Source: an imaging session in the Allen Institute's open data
# After the picture has gone: three waves of activity in a trained patch of mouse visual cortex

A picture appears for a quarter of a second and is replaced by grey. In this patch of primary visual cortex (V1), many excitatory neurons only then begin to respond. Of 82 cells with a clear preference among eight familiar pictures, 48 were most active while their picture was on the screen. Another 20 waited for it to vanish, and 14 were most active later still, in the blank gap before the next flash.

The two later groups lay almost entirely in one half of the imaged field. They also treated change differently: the early cells responded most when a picture had just changed, whereas the later cells were weaker then, partly because the mouse stopped running. Most of the remaining neurons stayed nearly silent for an hour, until a film woke them.

## The circuit and the experiment

Excitatory neurons in layer 2/3 of V1 combine input from layer 4, from their neighbours and from other cortical areas, and send the result to higher visual areas. Inhibitory interneurons keep their firing sparse. Here 242 of these excitatory cells were imaged 31 times a second, in one plane 175 µm deep and about 350 by 400 µm across. They expressed the calcium indicator GCaMP6f. The mouse was a four-month-old female, head-fixed and free to run on a disc.

For an hour, a natural picture flashed for 250 ms every 750 ms. After a variable number of repeats it changed to another of the eight, and a prompt lick earned water. Licking too early postponed the change. The mouse had seen these pictures in 13 earlier sessions. This was, however, the first session in which flashes were occasionally left out. Five minutes of grey screen came before and after the task, and a 30-second film was shown ten times at the end.

The mouse caught 115 of 219 changes, typically licking after 0.40 s, and licked on 4 of 31 sham changes. It cut short 528 of 783 trials by licking early. Its hit rate fell from 65% in the first 40 minutes to 29% in the last 20. It ran for three quarters of the task.

All measurements below come from this one session. Cell responses exclude the glow of the surrounding axons and dendrites (the neuropil), and ranges in brackets are 95% confidence intervals.

## 1. Different cells represent the picture at three different times

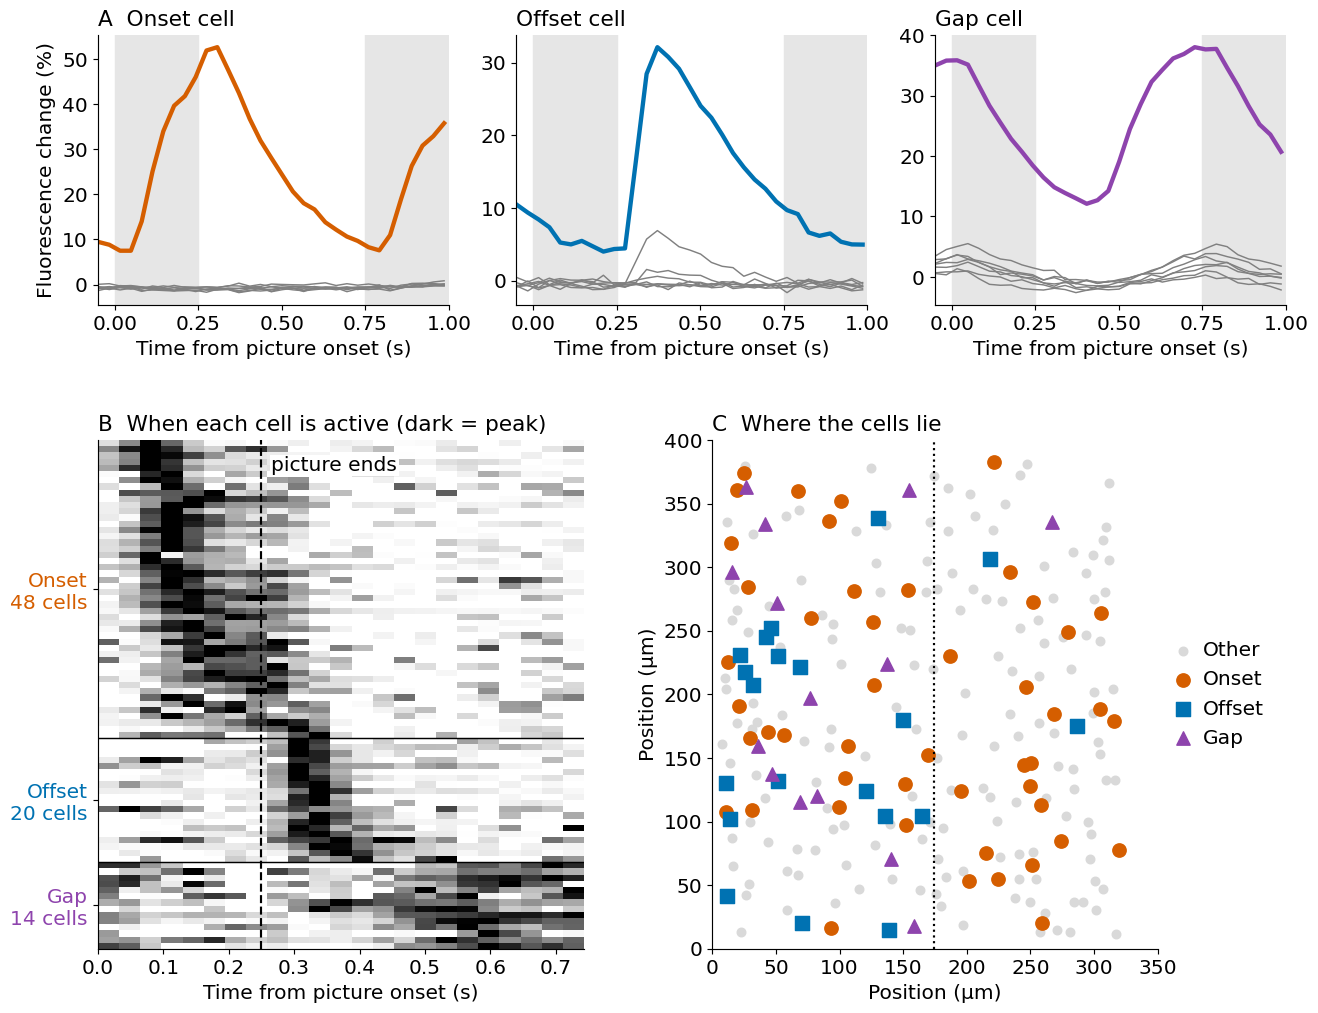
Panel A shows a strong example of each kind of cell, with its preferred picture in colour and the other seven in grey. Shading marks the flashes. Panel B shows all 82 cells with the indicator's slow decay removed.

The 48 **onset cells** peaked a median of 145 ms after their picture appeared. The 20 **offset cells** gave a brief, tightly timed burst about 90 ms after it disappeared. The 14 **gap cells** rose more slowly, peaked about 280 ms after it disappeared, and were cut off by the next flash. The divisions are partly a convenience, since onset cells varied widely in timing, but 74 of the 82 cells fell in the same group in two interleaved halves of the trials. Dozens of other cells had detectable but very small preferences and are left out of these groups.

The cells were highly selective. For 43 of the 48 onset cells and 16 of the 20 offset cells, no second picture produced even half the best response. Gap cells were broader, with a second-best response of typically 41% of the best. Cells seldom marked both ends of a flash: almost no onset cell had an offset response half as large as its onset response. Activity was also very unequal, with 18 cells supplying half of all the activity detected during the task.

The population therefore kept some record of the picture throughout the cycle. On held-out flashes, its activity identified the picture 76% of the time during the flash, 60% at offset and 38% in the gap, against a chance level of 12.5%. The pattern itself changed along the way. A readout trained on the flash scored only 29% at offset and 18% in the gap. Lingering fluorescence in onset cells does not explain the gap signal, since those 48 cells alone scored 19% there and the 14 gap cells scored 34%.

The offset burst is probably an ordinary visual response. When a picture gives way to grey, its dark regions brighten and its bright regions darken, so the cell sees something like a negative. The gap response is too slow for that and looks more like a rebound from inhibition. Delayed, stimulus-selective reactivation is known in mouse V1 (Funayama and colleagues, 2015), although that study did not see it clearly with flashes longer than 200 ms. Whether the mouse uses the gap activity as a memory is unknown.

## 2. The later cells share one side of the field

Of the 34 offset and gap cells, 31 lay in one half of the field (panel C). Onset cells divided 26 to 22, much like the recorded population as a whole. The difference is unlikely to be chance (p = 0.0005), and it held with both looser and stricter definitions of a responsive cell.

That half of the field was also dimmer, but poor visibility should hide onset cells too, and position predicted a cell's group better than local brightness did. The neuropil leaned the same way. Its offset response, relative to its onset response, was larger on that side for seven of the eight pictures, though often only slightly.

Mouse V1 is known to contain patches that favour light increments or decrements (Tring, Duan and Ringach, 2022), and such a patch could produce this bias. So could the map of visual space, since the two halves view somewhat different parts of each picture. A tilted imaging plane is a third possibility. Receptive fields were not mapped, and the pattern was noticed after the fact in a single field, so it needs repeating.

## 3. Repetition weakens the first wave and may strengthen the later ones

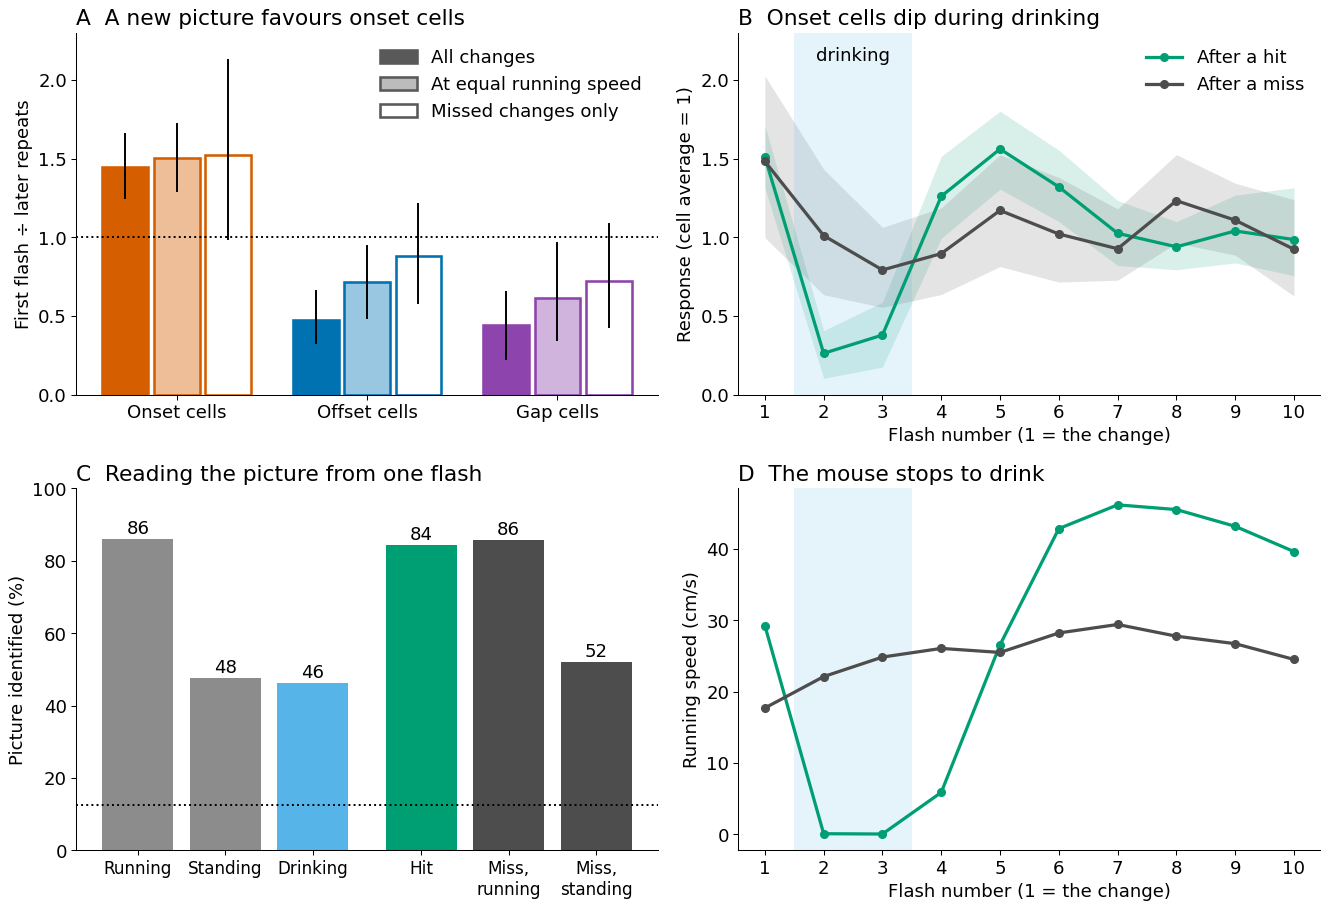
Onset cells responded about 1.5 times as strongly (1.3 to 1.7) to the first flash of their picture as to its fifth and later flashes (panel A). This is the familiar adaptation of this task, which a model with depressing synapses reproduces (Hu and colleagues, 2021). It was fast: when the mouse missed the change, the response was already near its steady level on the second flash. It was not universal, as 15 of the 48 cells showed no first-flash advantage.

The later cells went the other way. The first flash drew only 0.46 of the steady response from offset cells (0.30 to 0.65) and 0.42 from gap cells (0.16 to 0.67). Seventeen of 20 offset cells and 12 of 14 gap cells responded more to the repeats.

Much of this reversal comes from behaviour. A mouse that detects a change brakes just when the later cells would respond, and stopping weakens them. At equal running speed and time in the session, the onset ratio stayed at 1.5, but the offset ratio rose to 0.71 (0.49 to 0.95) and the gap ratio to 0.61 (0.35 to 0.96). Comparing missed changes only with the repeats that followed them gave 0.87 and 0.72, neither distinguishable from no effect. Picking cells by their average response also favours those that like repeats, but cells picked even-handedly and measured on separate trials kept the contrast, at about 1.6 for onset cells and 0.7 for offset cells.

The offset signal did become more informative with repetition. Even after missed changes, it identified the picture on 51% of first flashes and 75% of sixth flashes. The gap signal depended more on what the mouse did. It fell to chance just after a hit, but scored 30% just after a missed change, not far below its usual 38%.

One guess covers both directions. Repeating a picture adapts the inputs that it drives, which weakens the onset response and tips the balance toward cells that prefer its negative, as in an afterimage. Alternatively, the large first response may recruit inhibition that outlasts the flash and holds the later cells down.

Longer history mattered little. Onset responses to a change did not depend detectably on which picture came before (p = 0.3), or on how long that picture had been repeating. Gap activity just after a change did carry a trace of the old picture, but the trace vanished when only fresh rises in fluorescence were counted. It may be leftover calcium.

## 4. Drinking interrupts the picture signal

The largest effect of one trial on the following flashes came through behaviour. After a hit, the mouse stopped to drink, and onset responses to the next two flashes fell to 35% of their steady level (24 to 49%; panels B and D). The drop occurred in 42 of 48 cells. After a miss, the same two flashes drew about 90%. As the mouse set off again at a sprint, responses overshot, reaching about 1.4 times the later running level on the fifth to seventh flashes. An average over all changes would make this drinking pause look like deep adaptation.

Much of the dip reflects stopping. When the mouse stood still without licking, onset responses were 61% and offset responses 41% of their running size. The cost in information was large (panel C). A single flash could be identified 86% of the time during running, 48% during standing and 46% during drinking. Standing was commonest late in the session, but the contrast held within that period, at 82% against 48%.

Licking alone did not suppress the cells, since responses were if anything larger when the mouse licked on the run. The mouse did not close its eye to drink, the tissue moved sideways by only a micrometre or two, and the raw brightness of quiet cells fell by less than 2%. The eye did shift, but responses were still halved at matched eye positions. Drinking may suppress onset cells beyond standing alone, although that difference was inconsistent across cells.

Running is known to raise visual responses in these layers, together with the activity of several classes of interneuron (Pakan and colleagues, 2016). The pupil narrowed by about 6% during drinking, so a brief fall in running- and arousal-related drive is the likely cause. If these sparsely firing cells sit close to threshold, a modest loss of drive could remove most of the response.

## 5. An omitted flash misleads the mouse but only weakly mimics a change in these cells

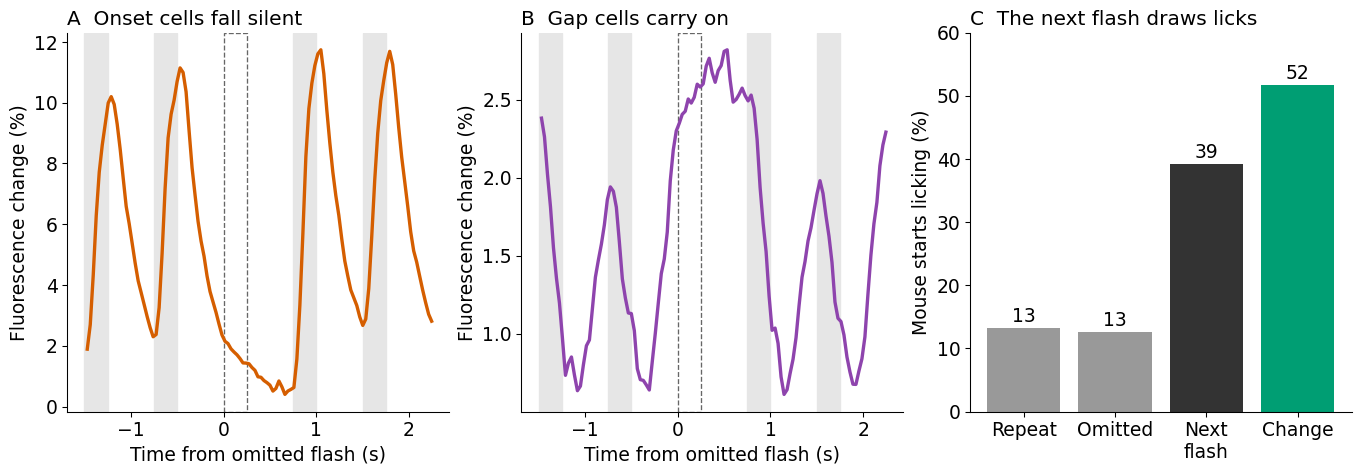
The 179 omissions were the first this mouse had met, yet they produced no burst of surprise. Onset and offset cells simply fell silent when their picture failed to appear (panel A shows onset cells; the dashed box marks the missing flash). None of the 242 cells was significantly more active during an omission than in the ordinary gap just before it.

Gap cells, taken together, carried on (panel B, averaged over all pictures). A real flash cut their activity to about a fifth of its level in the gap, whereas during an omitted flash it stayed at about 90%. A few strong cells dominated this average. They could be mistaken for omission detectors, but their rise began before the flash was due. Electrical recordings in this task likewise show visual cortical firing running on through omissions without a break (Nitzan and Buzsáki, 2025). VIP interneurons, which inhibit other interneurons, ramp up between familiar pictures and through omissions (Garrett and colleagues, 2020). They might be what releases the gap cells.

The mouse reacted one flash later (panel C). When not already licking, it began on 13% of ordinary repeats and 13% of omissions, but on 39% of the flashes that followed an omission, even though the picture was unchanged. Real changes drew licks on 52%. This error is known, and has been explained by synapses recovering during the longer pause, so that the old picture looks new (Hu and colleagues, 2021).

These cells recovered only part of the way. After an omission, the average onset cell responded at 1.13 times its steady level (0.97 to 1.32), against about 1.5 for a real change. The rise was clearer in the group's summed activity, which the strongest cells dominate, at 1.24 (1.10 to 1.38). The neuropil also recovered partly, 1.4-fold against 2.0-fold for a change. This fits the proposed explanation, but onset responses after an omission were about the same size whether or not the mouse licked, so they did not predict its individual errors.

Real changes told a similar story. Onset responses did not differ detectably between hits and misses (ratio 0.95, 0.69 to 1.49). The new picture could be identified on 84% of hits and on 86% of misses made while running, but on only 52% of misses made while standing, which were nearly half of all misses (panel C of the previous figure). When the running mouse missed a change, this patch usually had the information, which suggests that the failure lay downstream.

## 6. Preferences last the hour while individual strengths drift

Between the first and second half-hours, 46 of 48 onset cells and 18 of 20 offset cells kept the same preferred picture. Gap cells were less consistent, at 7 of 14, but they managed only 10 of 14 between interleaved trials, so noise explains part of this. Among strong responders picked from the first half-hour alone, 41 of 47 kept their preference.

There was no overall fatigue. In every ten-minute period, the mean onset response stayed between 0.90 and 1.04 of its session average. Meanwhile the hit rate more than halved and the pupil widened by 35%.

Individual cells were less steady. With running held constant, six of the 82 grew significantly stronger over the hour and five grew weaker, several by threefold or more. Preference is probably fixed by a cell's wiring, while its response size depends on how close it sits to threshold. The tissue also slid about 26 µm sideways during the task. The images were realigned, and the changes in response did not track changes in cell brightness, but a slow shift in focus cannot be excluded.

## 7. A film recruits a largely different population

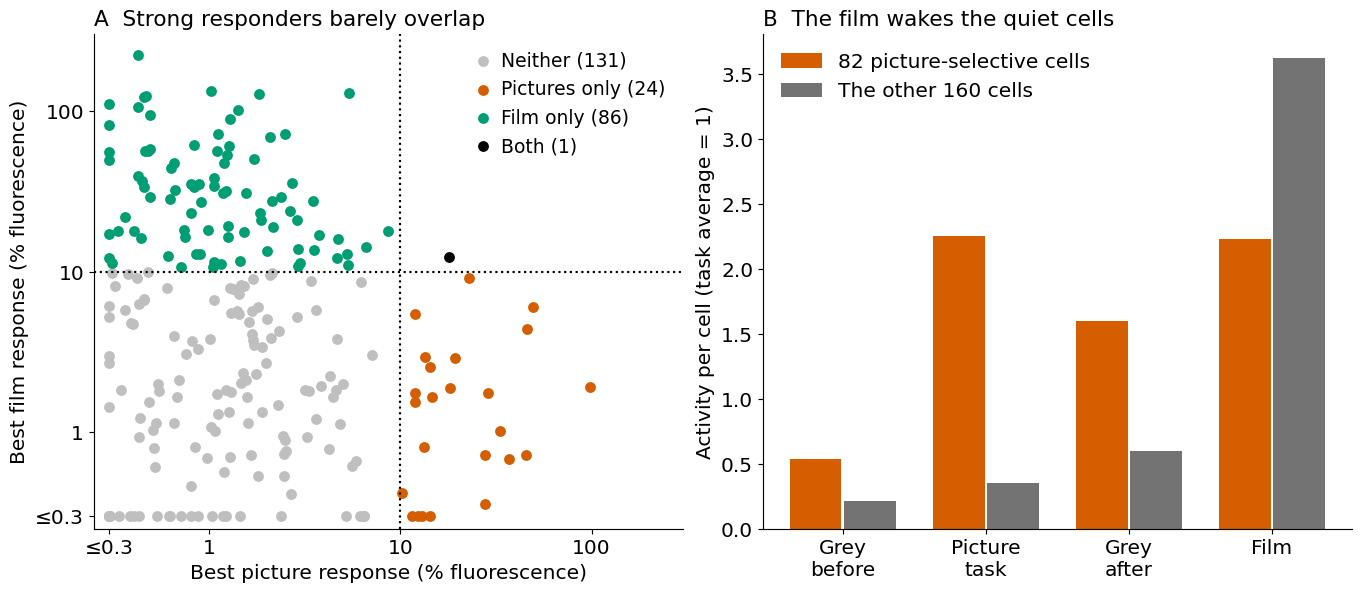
The quiet cells were not unresponsive. During the film, the 160 cells without a clear picture preference became ten times as active as in the task, while the 82 picture-selective cells kept the same average activity (panel B). Total activity tripled. The first showing drew about twice the activity of the later ones, which then held steady.

The strongest responders were almost entirely different cells (panel A). On held-out trials, 25 cells brightened by more than 10% for their best picture, and 87 did so at their best moment of the film. Only one did both, where independence predicts nine. The 18 cells that supplied half of the task's activity supplied 5% of the film's. Weaker picture responders overlapped more, and about a quarter of all 82 picture-selective cells passed the 10% mark in the film.

State explains only part of this. The circuit did become more active over the session, with nearly three times as much activity on the final grey screen as on the first. But the film more than tripled activity again relative to the grey period just before it, and it kept a nearly threefold advantage over the task during running at similar pupil sizes.

Familiar pictures are known to drive fewer excitatory cells than novel ones (Garrett and colleagues, 2020). It is tempting to think that training has assigned these pictures to a small, specialised group, but that is a guess. The film also moves and offers far more patterns than eight stills. In addition, cells are found by their activity, so those silent to both stimuli go uncounted, which exaggerates the separation. If as many cells were missed as were found, the expected overlap would be only four or five.

## What this patch does

In this trained mouse, a few highly selective layer 2/3 cells report each picture as it arrives. Others report its departure, and a few stay active across the blank. A change boosts the first group but not the later ones, so the timing of activity carries a clue to whether a picture is new. Most cells keep their preferred picture for an hour, while how strongly they respond depends heavily on whether the animal is moving. While the mouse runs, their onset responses identify the picture equally well whether or not it acts on a change.

